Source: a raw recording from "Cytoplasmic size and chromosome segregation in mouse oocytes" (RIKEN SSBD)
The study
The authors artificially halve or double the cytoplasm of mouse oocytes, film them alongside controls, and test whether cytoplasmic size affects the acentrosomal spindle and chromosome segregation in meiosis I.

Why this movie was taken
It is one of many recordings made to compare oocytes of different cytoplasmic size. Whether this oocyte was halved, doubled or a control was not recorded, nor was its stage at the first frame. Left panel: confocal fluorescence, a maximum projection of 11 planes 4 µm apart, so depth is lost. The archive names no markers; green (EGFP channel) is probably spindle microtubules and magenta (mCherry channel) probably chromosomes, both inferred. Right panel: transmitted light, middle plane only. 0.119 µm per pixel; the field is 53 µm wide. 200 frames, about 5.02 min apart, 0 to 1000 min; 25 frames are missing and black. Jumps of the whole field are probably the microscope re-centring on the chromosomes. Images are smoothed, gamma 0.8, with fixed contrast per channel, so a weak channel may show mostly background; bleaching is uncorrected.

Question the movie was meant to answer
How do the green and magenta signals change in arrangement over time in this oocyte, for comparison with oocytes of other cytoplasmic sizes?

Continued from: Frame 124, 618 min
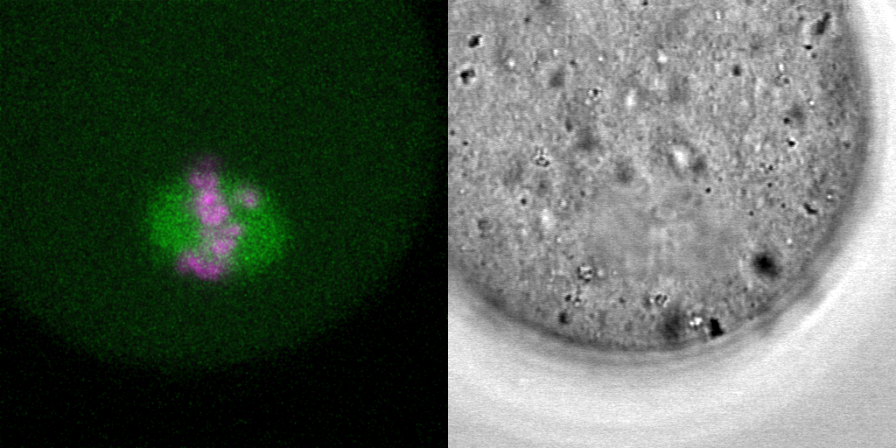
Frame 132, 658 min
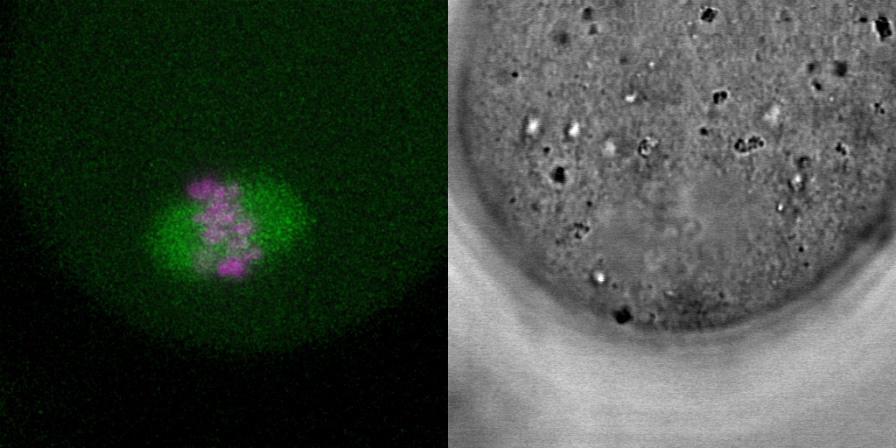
The oocyte holds its bipolar meiosis II spindle in a metaphase-like state, more than two hours after its chromosomes loosened. The probable dyads stay in a band about 12 µm wide and 5–7 µm deep. The body lying off the band at 618 min is no longer separate at 623 min, and another about 3 µm out at 653 min is not distinct at 658 min, so single dyads probably still oscillate while kinetochore attachments and motors centre them.

The microtubule mass lengthens gradually from about 17 to 19–20 µm, with rounded, broad ends. Continued assembly and kinesin-5 sliding could do this, but a tilt into the imaging plane would too. The axis swings again by roughly 20–30° after 638 min, while granules move along the cortex relative to the spindle, fitting cell rotation or cytoplasmic flow.

Sisters remain together. In other mouse eggs Emi2 restrains APC/C to hold metaphase II, but one hour of stability cannot prove arrest. Chromosomes stay about 6–8 µm from the visible cortex, without clear migration.

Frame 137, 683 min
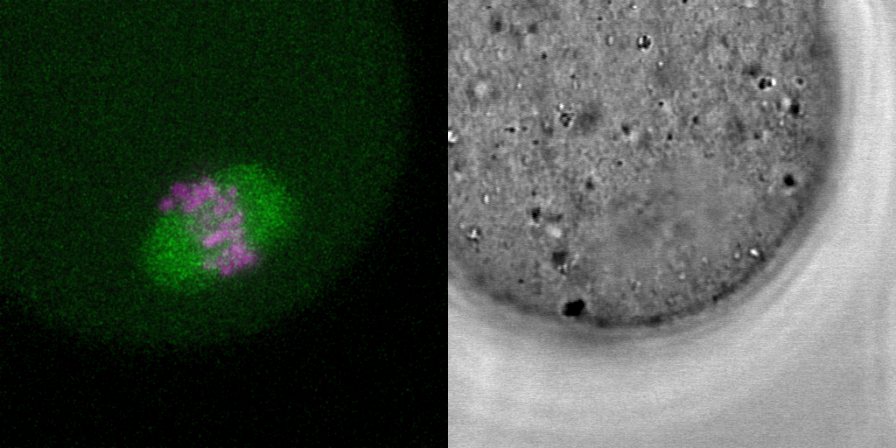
The oocyte holds its meiosis II spindle in a metaphase-like state, about 2 h 40 min after its chromosomes loosened. The microtubule mass stays about 19–20 µm long, with no further growth, so its earlier lengthening has levelled off and assembly and disassembly are probably near balance. The probable dyads stay in a band about 12–14 µm wide. Bodies at its ends rearrange by a few micrometres, and the edge looks more ragged at 683 min, which fits continued oscillation or slight tilt. No sister sets part.

The spindle turns again: its axis dips by 10–15° at 663–668 min, then swings back about 30° by 678 min. It ends roughly parallel to the nearest cortex. Between 668 and 678 min it also shifts about 3–4 µm relative to a dark granule near the cortex, if that is the same granule. Cytoplasmic flow or spindle sliding could do this, since rigid cell rotation in the imaging plane would not.

Chromosomes lie about 5–6 µm from the visible cortex, so a sustained approach is still not established.

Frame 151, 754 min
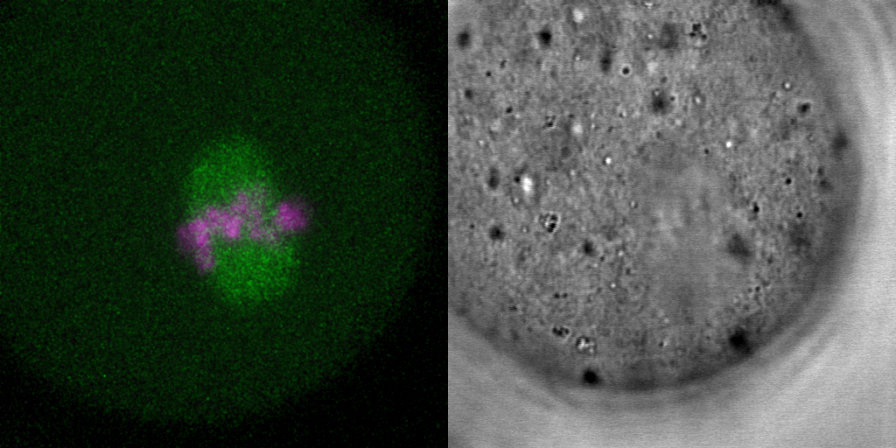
The oocyte still holds its meiosis II spindle in a metaphase-like state, nearly four hours after its chromosomes loosened. The microtubule mass stays about 20 µm long and no sister sets part. This strengthens the case for metaphase II arrest, which Emi2 maintains in other mammalian eggs by inhibiting APC/C (PMC4602232).

The probable dyads spread to about 9–11 µm along the axis at 709–729 min, then return to a band 5–7 µm deep by 744–749 min. A tilted plate explains this best, though oscillation may add to it. At 729 min some are elongated along the axis, as expected if sister kinetochores are pulled toward opposite poles. The band outspans the spindle's width, with a dense cluster at one end.

The axis dips slightly by 709 min, then swings roughly 90° the other way by 754 min. The chromosomes also change place: in projection they lie 16–17 µm from the cell's centre at 698–714 min but only about 8 µm at 749–754 min, most of the change coming within ten minutes of 739 min, while the cell stays about 59 µm across. The cortex blurs in the chromosomes' plane, so the oocyte has probably rolled, leaving the spindle above or below the cell's equator; inward drift cannot be excluded.

At 693–698 min a small body carrying both markers shows just outside the oocyte, probably a polar body, though whose is unclear.

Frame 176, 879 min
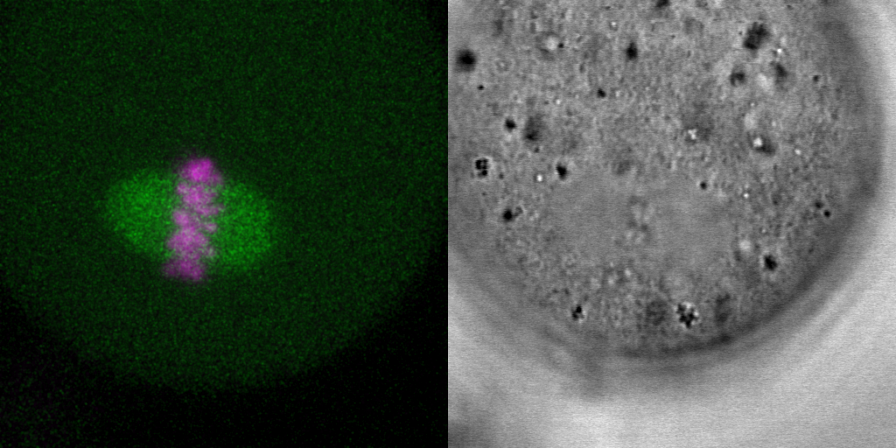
The oocyte still holds its meiosis II spindle in a metaphase-like state about six hours after its chromosomes loosened, making metaphase II arrest more likely. Sister chromatids do not part, and the microtubule mass stays near 19–21 µm with broad, rounded ends, so assembly and loss probably remain balanced. The probable dyads appear as separate bodies over a deeper band, about 8–10 µm, at 794–859 min, then form a tight plate about 15 × 5 µm at 879 min. This fits a tilted plate turning edge-on better than lost alignment and recovery.

The axis swings about 60–70° overall, with partial reversals at 814 and 839–849 min, while the granules change around it. The oocyte is probably rolling, though actin-driven flow could contribute.

The chromosomes show no sustained approach to the cortex: their centre stays about 7–12 µm from the cell's projected centre and 18–22 µm from its edge throughout. Their granule-poor zone is sharp in the middle transmitted plane while the cortex there is blurred, so the spindle still lies away from the cell's equator, and its true depth below the nearest cortex cannot be read.

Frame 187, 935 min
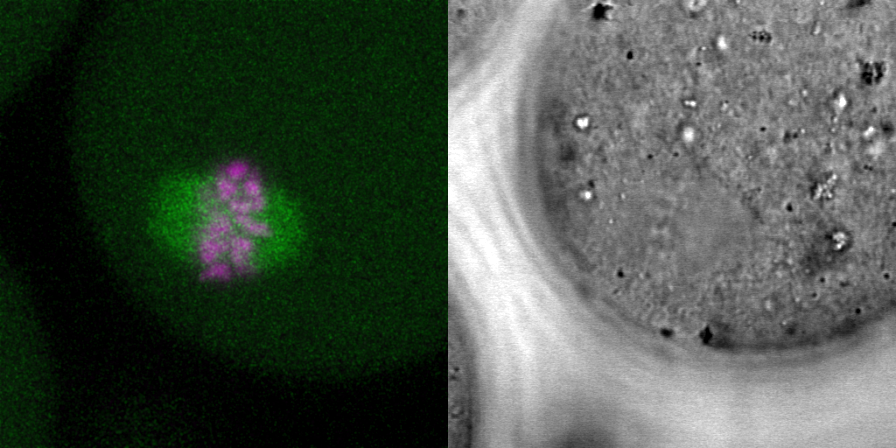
The oocyte still holds metaphase-like meiosis II nearly seven hours after its chromosomes loosened, further supporting metaphase II arrest. The probable dyads form a tight plate at 889–899 min. At 905 and 935 min they resolve into separate bodies in a band about 7–8 µm deep, with an intervening narrower view at 915 min. By 935 min the microtubule mass also measures only about 18–19 µm, down from about 20. Plate widening with apparent shortening fits tilt; some of the bodies look loosely paired across the plate, but no two sets move apart toward the ends, so this is not anaphase.

The spindle axis swings about 55° between 905 and 915 min, then most of the way back by 935 min, while different granules come into the middle plane. This rocking probably reflects the oocyte rolling, with actin-driven flow possibly contributing.

Chromosomes now lie about 5–6 µm from the visible cortex, versus about 9. The gap to the projected cytoplasmic edge shrinks too, so a changed section is not the whole explanation, but rolling could still mimic migration.

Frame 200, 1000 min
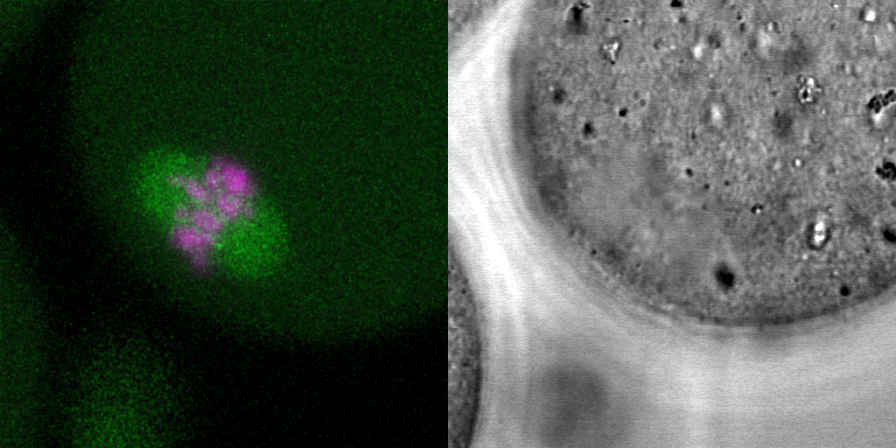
The oocyte still holds a metaphase-like meiosis II spindle nearly eight hours after its chromosomes loosened, the strongest support yet for metaphase II arrest, though no test of it. The spindle tilts until the plate is almost face-on at 965 min, with probable dyads spread over about 15 × 13 µm and the microtubule mass only about 16–17 µm long. By 990 min it returns to a tight band about 5–6 µm deep in a spindle about 21–22 µm long. This recovery supports tilt behind the shortening at 935 min. Bodies loosen again by 1000 min, but no sister sets part.

The axis ends nearly parallel to the cortex. The chromosomes' outer edge lies about 5 µm from the cell's projected margin, and their distance from its centre has risen from about 15 to 17–18 µm since 935 min. In other mouse eggs, actin-driven flow holds the spindle this way, but rolling could also bring it there, so migration remains unproven.

A blurred, rounded body with diffuse microtubule marker appears outside the cortex from about 940 min. At 970 min it also shows a weak, compact chromosome-marker signal, about twice that of the oocyte's cytoplasm. It is therefore probably a polar body at another depth, but whether it is this oocyte's or a neighbour's is unclear.

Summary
The oocyte uses CDK1-driven cycles to run two divisions without centrosomes, its chromosomes and probable microtubule organizing centres building each spindle. It began with an intact nucleus, which broke down at about 5–15 min. The probable microtubule marker rose among condensed chromosomes from about 30 min and levelled off by 55–65 min. Bivalents lined the microtubule mass, formed a tentative belt by 126–166 min, then congressed as a bipolar axis emerged by 191 min. A broad-ended, barrel-like spindle held a loose plate until at least 432 min, its apparent rounding at 352 min mostly tilt. Meanwhile the chromosomes' distance to the cell's projected edge fell slowly from about 16 to 11 µm, consistent with slow migration.

Homologues parted between 432 and 442 min, probably through APC/C and separase, and lay 28 µm apart by 457 min as a polar body formed. The midzone's connecting thread was nearly gone by 523 min. Without visibly re-forming a nucleus, the oocyte loosened its probable dyads at 523–538 min and had a bipolar meiosis II spindle by 588 min. It stayed metaphase-like to 1000 min, consistent with metaphase II arrest.

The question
The movie answers partly. In this oocyte, the probable microtubule signal changes from diffuse (0 min) to an unfocused mass (75–166), a bipolar barrel (191–432), a midzone (442–518) and a smaller bipolar spindle (588–1000). Probable chromosomes change from a perinucleolar rim to scattered bivalents, a plate, two sets (442–457), then one meiosis II plate (879 and 990 are clearest). No laggard was visible at 442–457 min, but correct segregation cannot be verified.

Marker identities are inferred. Projection and tilt limit spindle length, alignment and counts, and cell rolling obscures migration, above all in meiosis II. Cytoplasmic size was not recorded, but the projected outline fits a circle about 59 µm across throughout, against about 60 and 72 µm in two other recordings of the set and 70–80 µm for typical mouse oocytes (PMC4728387). That is about half the volume of the 72 µm cell, so this oocyte was probably halved. One oocyte still cannot show a size effect.

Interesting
1. The meiosis II spindle was shorter, about 15–17 µm at first and later 19–22 µm, versus 22–25 µm in meiosis I. The oocyte may scale spindles to chromatin amount or remaining tubulin. Moderate confidence, because of tilt. Test: measure tilt-corrected three-dimensional lengths across halved and doubled oocytes.

2. The spindle lay nearly parallel to the nearest cortex through much of meiosis I (about 65–90° from the cell's radius at 191–312 min and again at 402–432 min), even as both turned together, and the cortex first furrowed beside the midzone. Yet the polar body, about 20 × 26 µm, took only about 5% of the cell's volume. Forces acting after anaphase onset, such as the actin-driven push seen in other mouse oocytes (PMC6168559), may rescue asymmetry. Moderate confidence in the orientation, low in the cause. Test: image actin and block formins at anaphase onset in halved and control oocytes.

3. A granule-poor zone surrounds the spindle in both meioses (166, 658, 1000 min). The oocyte may exclude large organelles from the spindle, perhaps helping bivalents and dyads move freely. The zone is fairly certain in the middle plane; its function is a guess. Test: label vesicles and mitochondria, force organelles into it, and score alignment.

